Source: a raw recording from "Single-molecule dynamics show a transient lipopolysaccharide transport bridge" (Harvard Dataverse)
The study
The authors label one subunit (LptA, B, C, D or E) of the machine that carries LPS from the inner to the outer membrane and film single molecules in bacteria (inferred to be live Escherichia coli) by TIRF, which lights only the side of each cell next to the coverslip.

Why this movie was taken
It is one of many recordings collected to compare subunit behaviour between conditions. Here LptC, the inner-membrane-anchored subunit, is labelled (yellow to white; tag and exact dye unknown, 'JF dye' in the file name). Cells carry arabinose-inducible LptC(G153R), a mutant with disrupted binding to LptA; this is the control without arabinose. Blue is one inverted phase-contrast still taken about 29 s earlier and repeated, so it cannot show change and may be offset. 150 frames, 0.10 s apart, 0 to 15.2 s of a 51 s recording; no stimulus. Spot-rich 30.7 µm crop, 0.080 µm per pixel, smoothed, background-subtracted, fixed contrast (brightest objects saturate), no bleach or drift correction. Spots can vanish by bleaching, blinking or leaving the lit zone; some may be dye on the glass.

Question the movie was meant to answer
Without induction, where are the labelled LptC spots, and how do their position and brightness behave over time?

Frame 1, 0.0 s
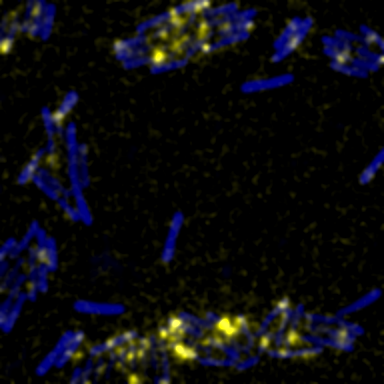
The Lpt machine carries freshly made LPS, the outer leaflet's barrier lipid, from the inner membrane across the periplasm to the cell surface. From other work, LptB's ATP hydrolysis drives LptF and LptG to pull LPS from the inner membrane and push it onto LptC's periplasmic domain, then along an LptA bridge to LptD/E in the outer membrane. LptC has a single membrane anchor, so an unbridged complex should diffuse in the inner membrane, whereas one docked through LptA to the outer membrane should be nearly immobile. The G153R mutant would compete with this docking; here it is uninduced, so bridging should be largely intact, barring leaky expression.

The labelled LptC is unevenly distributed between cells. Packed groups hold many discrete spots, while several isolated rods show almost none above background, which probably reflects uneven labelling or contact with the lit zone as well as LptC abundance. Moderate spots lie along cell bodies and near some ends, with no single preferred site. The saturated patches within the groups are probably several overlapping molecules or dye trapped between cells, and some spots sit where no cell outline is clear. One frame cannot separate bridged from diffusing LptC; persistence in place over the next seconds will begin to.

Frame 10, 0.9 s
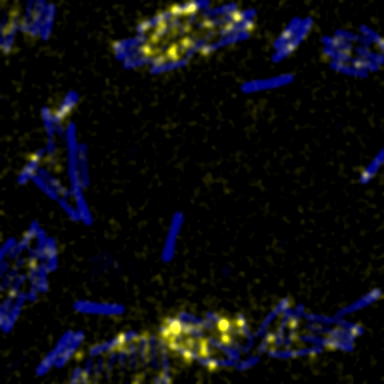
LptC shows two behaviours within the first second: most spots reshuffle, while a few hold their place. In the packed groups, many spots shift, fade or appear within one to three tenths of a second. The saturated patch low in the upper group is gone by 0.2 s, which argues against that one being stuck dye and suggests molecules that overlapped briefly. From other work, a one-helix inner-membrane test protein diffuses at about 0.4 µm²/s [PMC4276291], enough to cross a cell's width in a second, so this turnover fits unbridged LptC, although blinking, bleaching or leaving the lit zone could look the same.

By contrast, one very bright spot in the lower group stays put throughout, with a dimmer neighbour close by. That is what LptC docked through LptA would do, but its brightness suggests several molecules. Two dimmer, steadier spots sit still at that group's left end: one inside an oblique rod, one about 0.4 µm outside its outline. The first could be docked LptC; the second is probably dye on the glass, so stillness alone does not prove bridging. The amount of reshuffling suggests a sizeable mobile pool even without induction.

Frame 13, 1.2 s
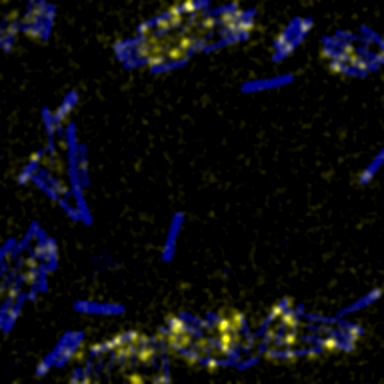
Docked-like and mobile LptC keep coexisting, and the best docking candidate now looks like more than one molecule. The very bright spot in the lower group holds its position but is clearly dimmer by 1.2 s, while its close neighbour stays in place and now matches it. Partial dimming without movement would fit a multi-molecule spot in which a dye bleached or blinked, or from which one LptC left; one dimmer frame could also be flicker. Two LptC sites staying put side by side is what separate bridges would look like, though clusters or stuck dye remain possible.

Around them, LptC still turns over quickly. A bright spot within the lower group is prominent only at 1.1 s, and another strengthens by 1.2 s among the cells to its right. The upper group dims overall while the neighbouring small cluster gains spots, so uniform bleaching alone cannot explain the changes. Molecules diffusing in the inner membrane, probably smeared during each exposure, could produce this, as could blinking.

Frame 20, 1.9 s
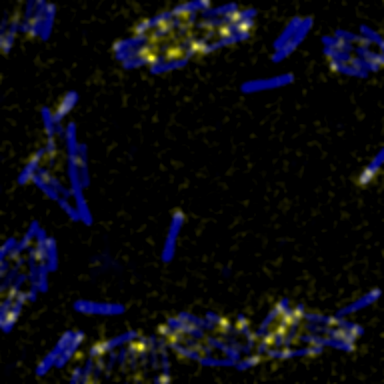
LptC at the best docking site persists: the upper spot of the close pair in the lower group holds its place through 1.9 s, brightening at 1.6 s and then weakening. Its lower neighbour fades from 1.6 s and is hard to find at the end. The rebound means the dimming noted at 1.2 s cannot be read as bleaching alone; blinking, or mobile LptC briefly overlapping a docked one, fits better. A strong spot to their left peaks at 1.3-1.4 s and has dispersed by 1.6 s, as expected for transient overlap.

The isolated rod gives a cleaner view, with no crowded neighbours. LptC appears faintly at one pole at 1.4 s, strengthens by 1.7 s, vanishes at 1.8 s and dimly returns at 1.9 s. This could be a single molecule blinking, or moving around the curved pole in and out of the lit zone. The rod at the field edge also keeps signal near one end, but two cells do not establish polar preference.

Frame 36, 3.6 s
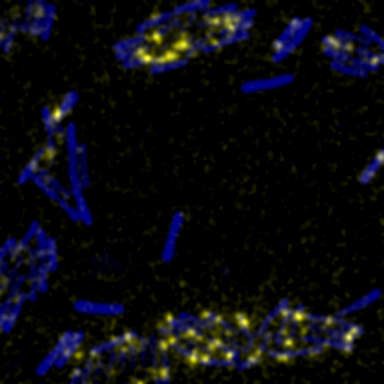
LptC keeps exchanging in most cells, but a few sites last longer. In the lower group, one spot in the left cluster keeps its place to within about 0.1 µm through this interval, and another at the right cluster's far end does so from 2.3 s, as docking would predict. A spot beside the gap between the clusters only recurs within a few tenths of a micrometre, so successive molecules explain it better. Spots remain numerous at 3.6 s, so labelled LptC has not been widely bleached.

The short rod at the top of the loose trio is easier to read. Its LptC signal shifts along the body until 2.8 s, then one spot holds from 2.9 to 3.6 s at its lower end, brightening. LptC docking there and being joined by more molecules would explain this, though some could sit in the touching cell.

The isolated rod's pole lights again, mainly at 2.8-3.1 s, then goes dark. At the field-edge rod, signal shifts from the pole to further along the body by 3.6 s, weakening the idea of polar retention. A cell-free spot stays in one place from 2.6 to 2.9 s and vanishes: probably dye landing briefly on the glass, showing that short stays need not be LptC.

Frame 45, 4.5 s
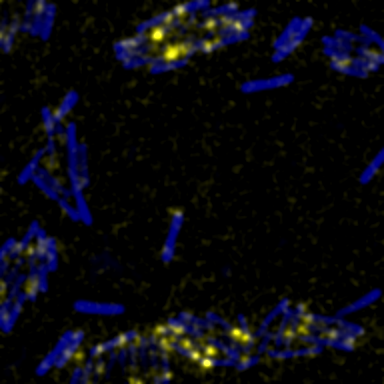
LptC remains mostly mobile, but the short rod atop the loose trio keeps a docked-like site. The spot at its lower end stays within about 0.1 µm while its brightness falls in two similar drops, at 3.7 s and near 4.1 s, leaving a dim spot still in place at 4.5 s. Several LptC molecules held at one site and lost one at a time, by bleaching or release, would do this; lateral spreading would have moved the signal along the body. Docking through LptA would hold them, as would a small cluster.

In the lower group, LptC beside the gap between clusters stays in the same roughly 1 µm region but shifts, broadens and ends as two spots. Several molecules in a crowded area explain this better than one fixed bridge. In the upper group, two neighbouring sites are bright around 3.9 s, weaken, then brighten near the same places at 4.5 s, consistent with blinking docked LptC or repeated visits.

The isolated rod shows faint signal at both ends at 4.5 s, too far apart for one membrane protein within an exposure, so it probably holds at least two labelled molecules. The field-edge rod goes dark between 4.3 and 4.5 s, through bleaching, blinking or exit from the lit zone.

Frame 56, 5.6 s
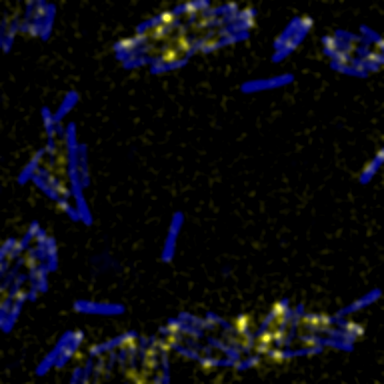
LptC continues to exchange quickly, but one molecule now arrives and stops. In the field-edge rod, which relights from 4.9 s and so was not fully bleached, a new spot appears in a single step at 5.4 s, close to where the cell leaves the field. It keeps one place and one brightness level to 5.6 s. LptC caught by LptA would do this; a dye landing under the cell could look alike.

In the isolated rod, LptC brightens at the upper pole at 4.9 s and at the opposite pole by 5.1 s, fades at both by 5.2 s and is then dark. The poles are over 3 µm apart, too far for a membrane protein to diffuse in 0.2 s, which supports at least two molecules, each probably slipping around a curved end or blinking.

In the lower group, the site beside the gap empties at 4.9 s and refills by 5.6 s, so one steadily visible bridge does not explain it. A spot at that group's lower edge is bright until 4.9 s, inconspicuous at 5.2 s and back near the same place by 5.4 s, through blinking or a returning molecule. In the upper group, an upper-side site brightens after 4.5 s and holds to 5.6 s, another docking candidate.

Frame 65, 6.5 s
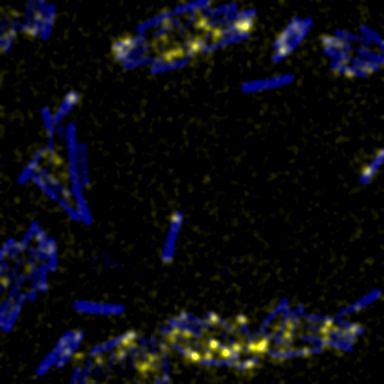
LptC now holds several sites long enough to suggest docking or confinement. At the field-edge rod, the spot that arrived at 5.4 s stays in place in every frame at a steady, modest brightness, as one immobilised molecule would, while other LptC nearer the visible end dims at 6.3 s and returns. In the upper group, the bright site on the upper side keeps its place through 6.1 s, a stay of about 1.6 s, and is gone soon after 6.2 s, through release, bleaching or blinking. In the lower group, two bright sites stay about 1 µm apart from 6.2 to 6.5 s, shifting only a few tenths of a micrometre. The bright lower-edge spot of the last note is not clearly maintained, which weakens that candidate.

Sparser cells also show LptC at poles. It gathers at the outer pole of the short rod atop the loose trio from 5.9 s. The isolated rod lights at its upper pole, then its lower one, then both, again requiring at least two molecules. Longer retention at poles is possible, but membrane curving edge-on to the light path could also concentrate signal from mobile LptC there.

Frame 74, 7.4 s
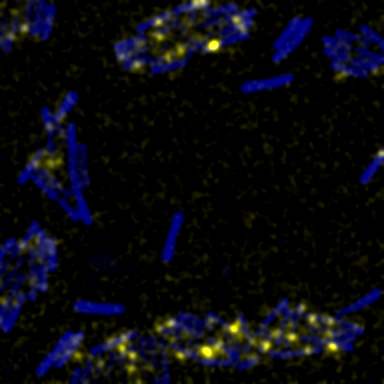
LptC lingers at most sites only briefly, but one stay is now long. At the field-edge rod, the spot farther along the body has kept its place and brightness since 5.4 s, two seconds in all, while the LptC nearer the visible pole clears. A protein free in the inner membrane would have moved well over a micrometre in that time, so this one is docked, trapped in a cluster or stuck.

In the lower group, one of the two bright sites from the last note is lost between 6.8 and 6.9 s. The other holds its place until 7.1 s, when a second spot lies just over 1 µm away; from 7.3 s only that newcomer is bright. Because both were visible together, the position change need not be one molecule sliding: docked LptC going dark beside a newly arrived one would explain it. In the upper group, a lower-edge site stays from 7.1 to 7.4 s, and a spot near its lower-left corner appears at 7.1 s and also holds: two new docking candidates.

The isolated rod's upper pole darkens by 7.1 s, after being lit through 6.9 s. The short rod's outer pole, occupied for about a second, clears while weak signal appears toward its inner end, suggesting escape by diffusion, though a second molecule could do this.

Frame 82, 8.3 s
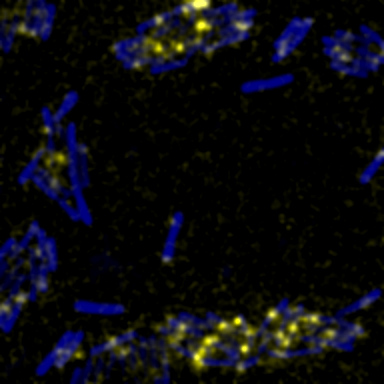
LptC keeps three steady sites while most of it reshuffles. The field-edge spot, the spot at the upper group's lower-left corner (since 7.1 s) and a spot at the far right end of the lower group (from 7.5 s) each stay within about 0.1 µm through 8.3 s, as docking through LptA would produce; clusters or stuck dye remain possible.

Other stays are shorter. The upper group's lower-edge candidate stays bright through 7.5 s, weakens by 7.8 s and is lost by 8.0 s. An interior site in that group then brightens and holds from 7.9 to 8.3 s, too far away to be assumed the same molecule. In the lower group, LptC at the bright site low in the left cluster dims at 7.8-7.9 s, rebounds in place at 8.0 s and is gone by 8.2 s. A blinking docked molecule or a second LptC arriving would both fit. The spot about 1 µm away at 8.3 s could be LptC released and diffusing, or another molecule.

The isolated rod, nearly dark at 8.0 s, lights near both ends at 8.2 s, again requiring two molecules. Spots remain plentiful in the groups, so bleaching has not depleted the labelled pool.

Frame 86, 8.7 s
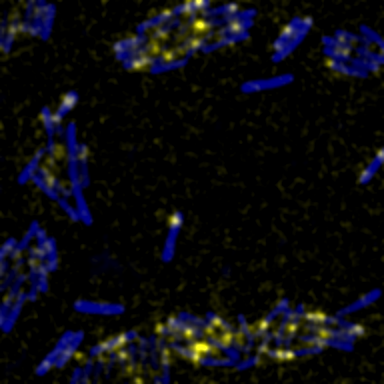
LptC at several sites now behaves more like docked protein than its neighbours do. In the right-hand cluster of the lower group, a bright, well-separated spot stays within about 0.1 µm in every frame from 7.8 to 8.7 s while the spots around it rearrange. The upper group's lower-left spot and the field-edge spot also continue. In the upper group, an interior site, probably the one noted last time, dims at 8.5 s and rebounds in place by 8.6 s. Attachment through LptA, with dye blinking at the interior site, would explain these, but confinement, clustering or stuck dye are not excluded.

Low in the left cluster, LptC appears as several spots at 8.5 s and one saturated patch at 8.6 s, so overlapping molecules fit better than a single bridge.

The isolated rod's lower pole darkens between 8.5 and 8.6 s, then its upper pole brightens. Faint upper signal was already present, so this is probably two molecules rather than pole-to-pole travel. Poles also light at the field-edge rod (8.4-8.6 s) and the short rod (by 8.6 s), showing that LptC returns to, or relights at, sites that had emptied.

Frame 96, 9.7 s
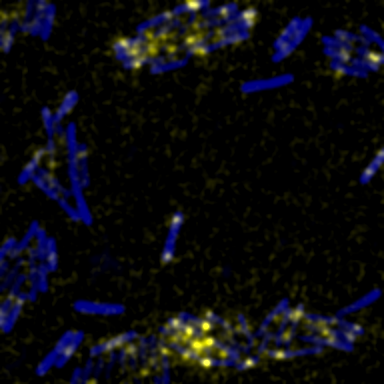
LptC shows clear immobile spots, and one control shows how a lone label looks. The spot outside the oblique rod, probably dye on the glass, keeps its place and brightness until 9.6 s and then goes out in one step, the mark of a single dye bleaching. It had stayed lit in every frame, so this dye need not blink often, and LptC spots that vanish within tenths of a second have more probably moved. The field-edge spot is about as bright and still holds after 4 s, as one LptC docked through LptA would, though dye beneath the cell could match it.

Inside the left cluster of the lower group, a bright spot keeps its place to within about 0.1 µm in every frame from 8.7 to 9.7 s while neighbours appear, merge and vanish; its brightness suggests more than one molecule. The upper group's lower-left spot persists too, but its interior site is lost by 8.9 s and the right-cluster spot by 9.2 s, through release, bleaching or blinking.

In the isolated rod, LptC marks the upper pole throughout, and the lower pole lights at 9.0 s, nearly darkens, then stays lit from 9.4 s. The short rod's pole empties by 9.5 s.

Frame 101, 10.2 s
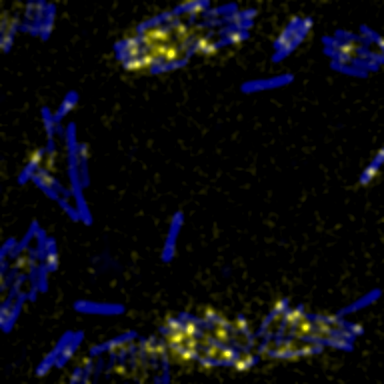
LptC in the isolated rod moves off its pole. The lower-pole spot, still in place at 9.7 s, lies about 0.5 µm inward at 9.8 s and about 0.7 µm inward by 10.0 s, dimming as it goes. That speed suits a protein diffusing in the inner membrane and would need a second molecule to mimic it, so polar LptC here is not firmly docked. The upper pole drops between 9.9 and 10.0 s without visible travel, by blinking, bleaching or exit from the lit zone, and the cell is dark by 10.2 s.

LptC in the left cluster of the lower group keeps behaving as if docked. The bright spot of the last note stays within about 0.1 µm to about 10.1 s, some 1.5 s in all, much as attachment through LptA would produce, though its brightness points to several molecules. Another spot just over 1 µm away holds through 9.9 s but is lost by 10.0 s. The field-edge spot and the upper group's lower-left spot also hold, the latter now for 3 s.

On the upper edge of the upper group, a saturated patch stays within about 0.3 µm through 10.1 s, then dims sharply, so several molecules fit better than one bridge.

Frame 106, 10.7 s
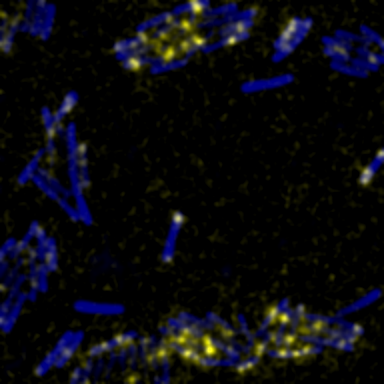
LptC returns to the isolated rod's poles, so the darkness in the last note was not complete bleaching of its labelled molecules. The upper pole is barely detectable at 10.4-10.5 s, strengthens at 10.6 s and is brighter still at 10.7 s, while the lower pole lights faintly from 10.6 s. Two molecules blinking, or slipping round the curved ends into the lit zone, would do this.

In the lower group, LptC at the left cluster's lower edge stays within about 0.3 µm through 10.5 s, then drops to a weak smear by 10.6 s. That resembles a short docking, though its saturation suggests several molecules. The left cluster's interior docking candidate can no longer be followed securely: bright sites near it shift, fade and reappear, leaving a new saturated patch at 10.7 s, so a lasting bridge there is not established.

LptC also brightens briefly on the upper group's top edge, peaking at 10.5-10.6 s, while the field-edge rod's signal settles closer to its visible pole.

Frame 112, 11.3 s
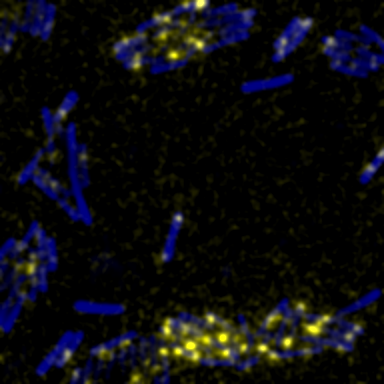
LptC at the longest-held site meets a second molecule. In the oblique rod left of the lower group, a dim spot has stayed within about 0.1 µm since the start, as docked LptC or a dye trapped under the cell would. From 10.8 s it more than doubles in brightness, and by 11.2 s it is back near its old level in the same place. Another LptC passing over it or pausing beside it explains this best.

LptC in the left cluster of the lower group pauses at resolvable sites as the saturated patch there separates into spots. One stays within about 0.1-0.2 µm from 10.9 to 11.2 s, then dims. Two brighter spots on either side of it hold from 11.2 to 11.3 s. Short docking would explain this, but such stays also fit chance pauses. In a cell at the left edge of the right cluster, signal stretches along the body at 10.8-10.9 s and weakens by 11.2 s, as mobile LptC would.

On the upper group's top edge, LptC is bright again from 11.1 to 11.3 s, so the brightening I called brief marks a recurring site. The isolated rod keeps LptC at both poles, the upper peaking near 11.1 s. The field-edge rod's visible pole empties while the fixed spot remains farther inward.

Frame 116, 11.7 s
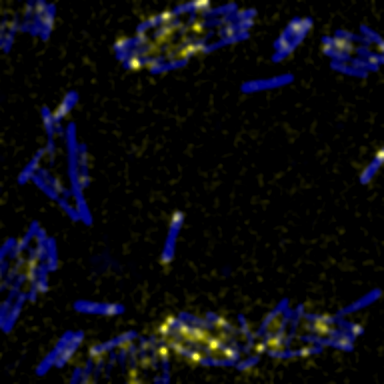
LptC at the left edge of the lower group's left cluster behaves as if docked: one bright spot, present since 11.0 s, stays within about 0.1 µm to 11.7 s while neighbouring spots rearrange. LptA bridging would hold it this way, but its brightness suggests several molecules and a small cluster or stuck dye could too. Inside that cluster, one of the bright pair from the last note is lost by 11.5 s. A spot about 1 µm away then holds through 11.7 s, dimming once in between; transfer or a different molecule would look alike.

The upper group's top-edge site stays bright throughout, supporting repeated or sustained docking, though its brightness suggests several molecules.

The horizontal rod, dark apart from faint flickers since about 2.7 s, shows LptC near both ends at 11.5 s, then mainly at one through 11.7 s. Labelled molecules probably entered the lit zone or recovered from blinking, so dark cells need not lack LptC. The isolated rod's poles dim and relight separately, again indicating at least two molecules. In the oblique rod, signal spreads about 0.5 µm from the long-held site at 11.4-11.5 s, so at least one molecule there is mobile.

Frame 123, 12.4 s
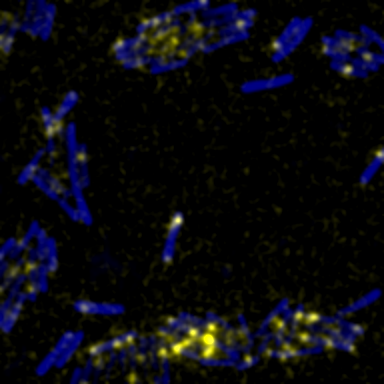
Docked-like LptC persists at some sites and ends at others. At the left edge of the lower group's left cluster, the bright spot first seen at 11.0 s is still in place at 12.4 s. At the field-edge rod, the fixed spot doubles in brightness at 11.7-11.8 s and then returns to its old level without moving: a second LptC joining briefly fits, and the first has now held for 7 s. By contrast, the upper group's lower-left spot drops sharply after 12.0 s, ending a stay of nearly 5 s; it had been brighter than one label, so several molecules were probably held there. The oblique rod's long-held signal is gone by 12.3 s. Release or bleaching could end either.

Elsewhere stays are shorter. A bright spot at the lower edge of the left cluster holds from 11.7 to 12.0 s and is gone by 12.2 s, and one at its upper left edge, lit since 11.5 s, holds through 12.3 s. The top-edge site of the upper group dims after 12.0 s.

The horizontal rod's signal switches ends between 12.0 and 12.2 s. That is over 2 µm, too far for likely membrane diffusion, so two molecules lighting separately fits better. The isolated rod's upper pole is brightest at 12.4 s, so its LptC is still not bleached out.

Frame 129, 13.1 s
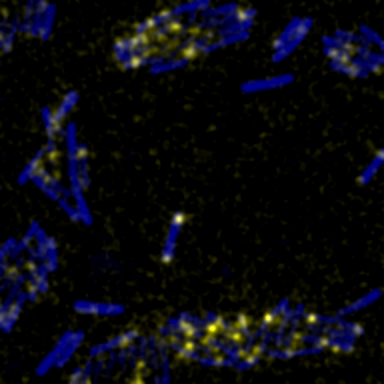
LptC gives both a new pause and a clear case of movement. At the left edge of the lower group's right cluster, a compact spot appears by 12.6 s and stays within about 0.3 µm through 13.1 s, while a second, about 1 µm away, remains visible at 12.6 s. It is therefore probably a separate molecule pausing there, as LptA bridging would allow, though half a second also fits confinement. Along that cluster's top edge, another site dims at 12.8 s and relights near the same place by 12.9 s. In the horizontal rod, LptC near one end at 12.4 s lies about 0.7 µm inward by 13.1 s after intermediate positions, which suggests slow diffusion along the body, and a second spot shows near the far end.

In the left cluster, the saturated patch survives to 12.5 s, then breaks into a streak. From 12.8 s a bright spot holds about 1 µm away: one separating molecule that paused, or a newcomer. The left-edge spot there ends at about 12.9 s after almost 2 s, while the field-edge spot continues.

The isolated rod keeps LptC at both poles throughout, with little along its body. Docking, polar confinement or curved membrane seen edge-on would all fit.

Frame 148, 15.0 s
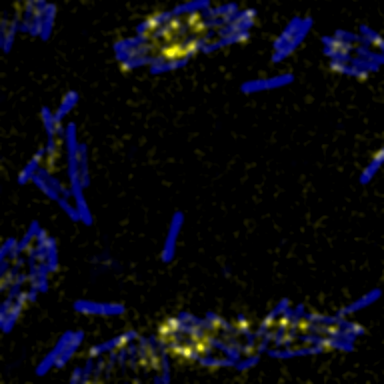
LptC gives a strong docking candidate in the lower group's right cluster. A compact spot sits at the same place, within about 0.1 µm, from 13.7 to 15.0 s, dimming only around 14.4 s. Docked LptC with a blinking dye would do this; repeated visits or a small cluster remain possible. Its brightness exceeds that of the single fixed spots at the field-edge rod and at the group's far right end, both still in place after 9.6 and 7.5 s. The cluster's left-edge candidate from the last note is lost by 13.4 s, and the bright spot about 0.5 µm away at 13.7 s could be the same molecule released, or another.

In the isolated rod, the lower pole is empty for only about 0.2 s, at 13.6-13.7 s, while weak LptC signal lies inward along the body; it is bright again by 13.8 s and dark from 14.2 s. A brief excursion off the pole and back would explain this, as would two molecules, and it weakens fixed polar docking. The upper pole fades from 14.2 s and the cell is dark at 14.7-15.0 s; bleaching is possible, but earlier darkness reversed.

Spots remain plentiful in the groups, so without induction mobile LptC, short stays and a few long ones coexist.

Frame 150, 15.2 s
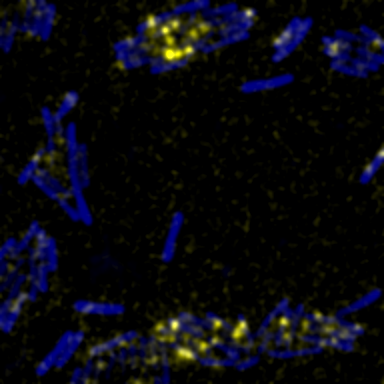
LptC ends this stretch as it began, with a few held molecules among many moving ones. The field-edge spot is still in place at 15.2 s, almost 10 s after it arrived, and the one at the lower group's far right end after nearly 8 s; both sit over cells and, unlike passing LptC, barely change position. In the right cluster, the compact spot of the last note also keeps its place while neighbours change. A brighter spot near that cluster's right end peaks at 15.1 s and is lost by 15.2 s, as expected for passing LptC or a blink. Attachment through LptA would explain the held spots, but a small cluster or stuck dye is not excluded.

The upper group's saturated lower-edge patch stays put but looks like several adjoining spots by 15.2 s, so it is several molecules rather than one bridge. A nearly dark cell pair lights along one side from 15.1 s, and the short rod's outer pole by 15.2 s, so labelled LptC still enters the lit zone or recovers from blinking. The isolated rod stays essentially dark.

Without induction, LptC is therefore spread over bodies and poles, mostly changing within tenths of a second, with a minority held for seconds; bridging is plausible but unproven.

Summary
The Lpt machine moves LPS, the outer leaflet's barrier lipid, to the cell surface. From other work, LptB ATP hydrolysis drives LPS from LptF/G onto LptC, then along LptA to LptD/E. LptC should diffuse in the inner membrane when unbridged and nearly stop when LptA links it to the outer membrane; an inner-membrane protein tied to outer-membrane proteins by a colicin-induced bridge slows in this way [PMC5852019].

LptC showed both behaviours throughout 0-15.2 s. In the packed groups most spots shifted, merged or vanished within tenths of a second. A minority held for seconds: in an oblique rod from 0 to at least 10.6 s, at the field-edge rod from 5.4 to 15.2 s, at the lower group's right end from 7.5 to 15.2 s and in the upper group from 7.1 to 12.0 s, besides stays of 1-2 s (8.6-10.1, 11.0-12.9, 13.6-15.2 s). A cell-free spot, probably dye on glass, stayed until 9.6 s and went out in one step, without a dark frame before. This dye can therefore stay lit for seconds, which makes movement a likelier cause of quick losses than blinking. Labelled signal over the cells fell by about a fifth, so bleaching had not exhausted the pool.

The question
The movie answers this partly. Position: without induction, LptC spots lie along cell bodies and at poles, dense in packed groups and sparse in several isolated rods, with no single site shared by all cells (0.0, 4.5, 8.7, 11.3, 15.2 s). Over time, about 84% of stays lasted 0.3 s or less. Stays of at least 1 s numbered 117, against about 20 expected by chance when frame order is shuffled, and took in about 19% of spot detections; seven lasted 4 s or more. Brightness fluctuates, sometimes in steps (short rod, 3.6-4.6 s). LptA docking is plausible for the held spots, but crowding, clusters and stuck dye prevent proof. The effect of LptC(G153R) is not shown here: by the same measure, stays of at least 1 s took in 19-35% of detections in three uninduced recordings and 23-27% in two induced ones, which overlap, and crowding and label density differ.

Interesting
1. LptC at the field-edge rod appears in one step at 5.4 s and stays within about 0.1 µm to 15.2 s, briefly doubling in brightness at 11.7-11.8 s, while other LptC moves along the same cell. This could be one molecule docking through LptA, or a dye landing under the cell. The stay is certain, its cause is not. Ask whether such stays disappear when LptA is depleted.

2. LptC in the isolated rod lights mainly at the poles, rarely along the body (4.5, 9.4-9.7, 11.3 s), yet it moved about 0.7 µm inward at 9.7-10.0 s. This could mean loose polar confinement, or curved membrane concentrating signal. The pattern is fairly certain in this cell, its cause is not. Compare with a freely diffusing inner-membrane protein, and tilt the illumination to see whole cells.

3. LptC brightens repeatedly near the lower edge of the upper group, within about 0.4 µm (4.5, 11.3, 15.2 s). Outer-membrane LptD/E clusters could recapture LptC there; overlapping molecules or an aggregate could look alike. Confidence is low. Image LptD in a second colour, and ask whether induced G153R or LptA depletion removes the recurrence.

4. Labelled LptC differs strongly between cells: the horizontal rod beneath the upper group stays dark, while that group is full of spots. Uneven labelling, abundance or contact with the lit zone could explain it. The difference is clear, its cause is unknown. Add saturating dye and a membrane marker, then measure total LptC per cell.

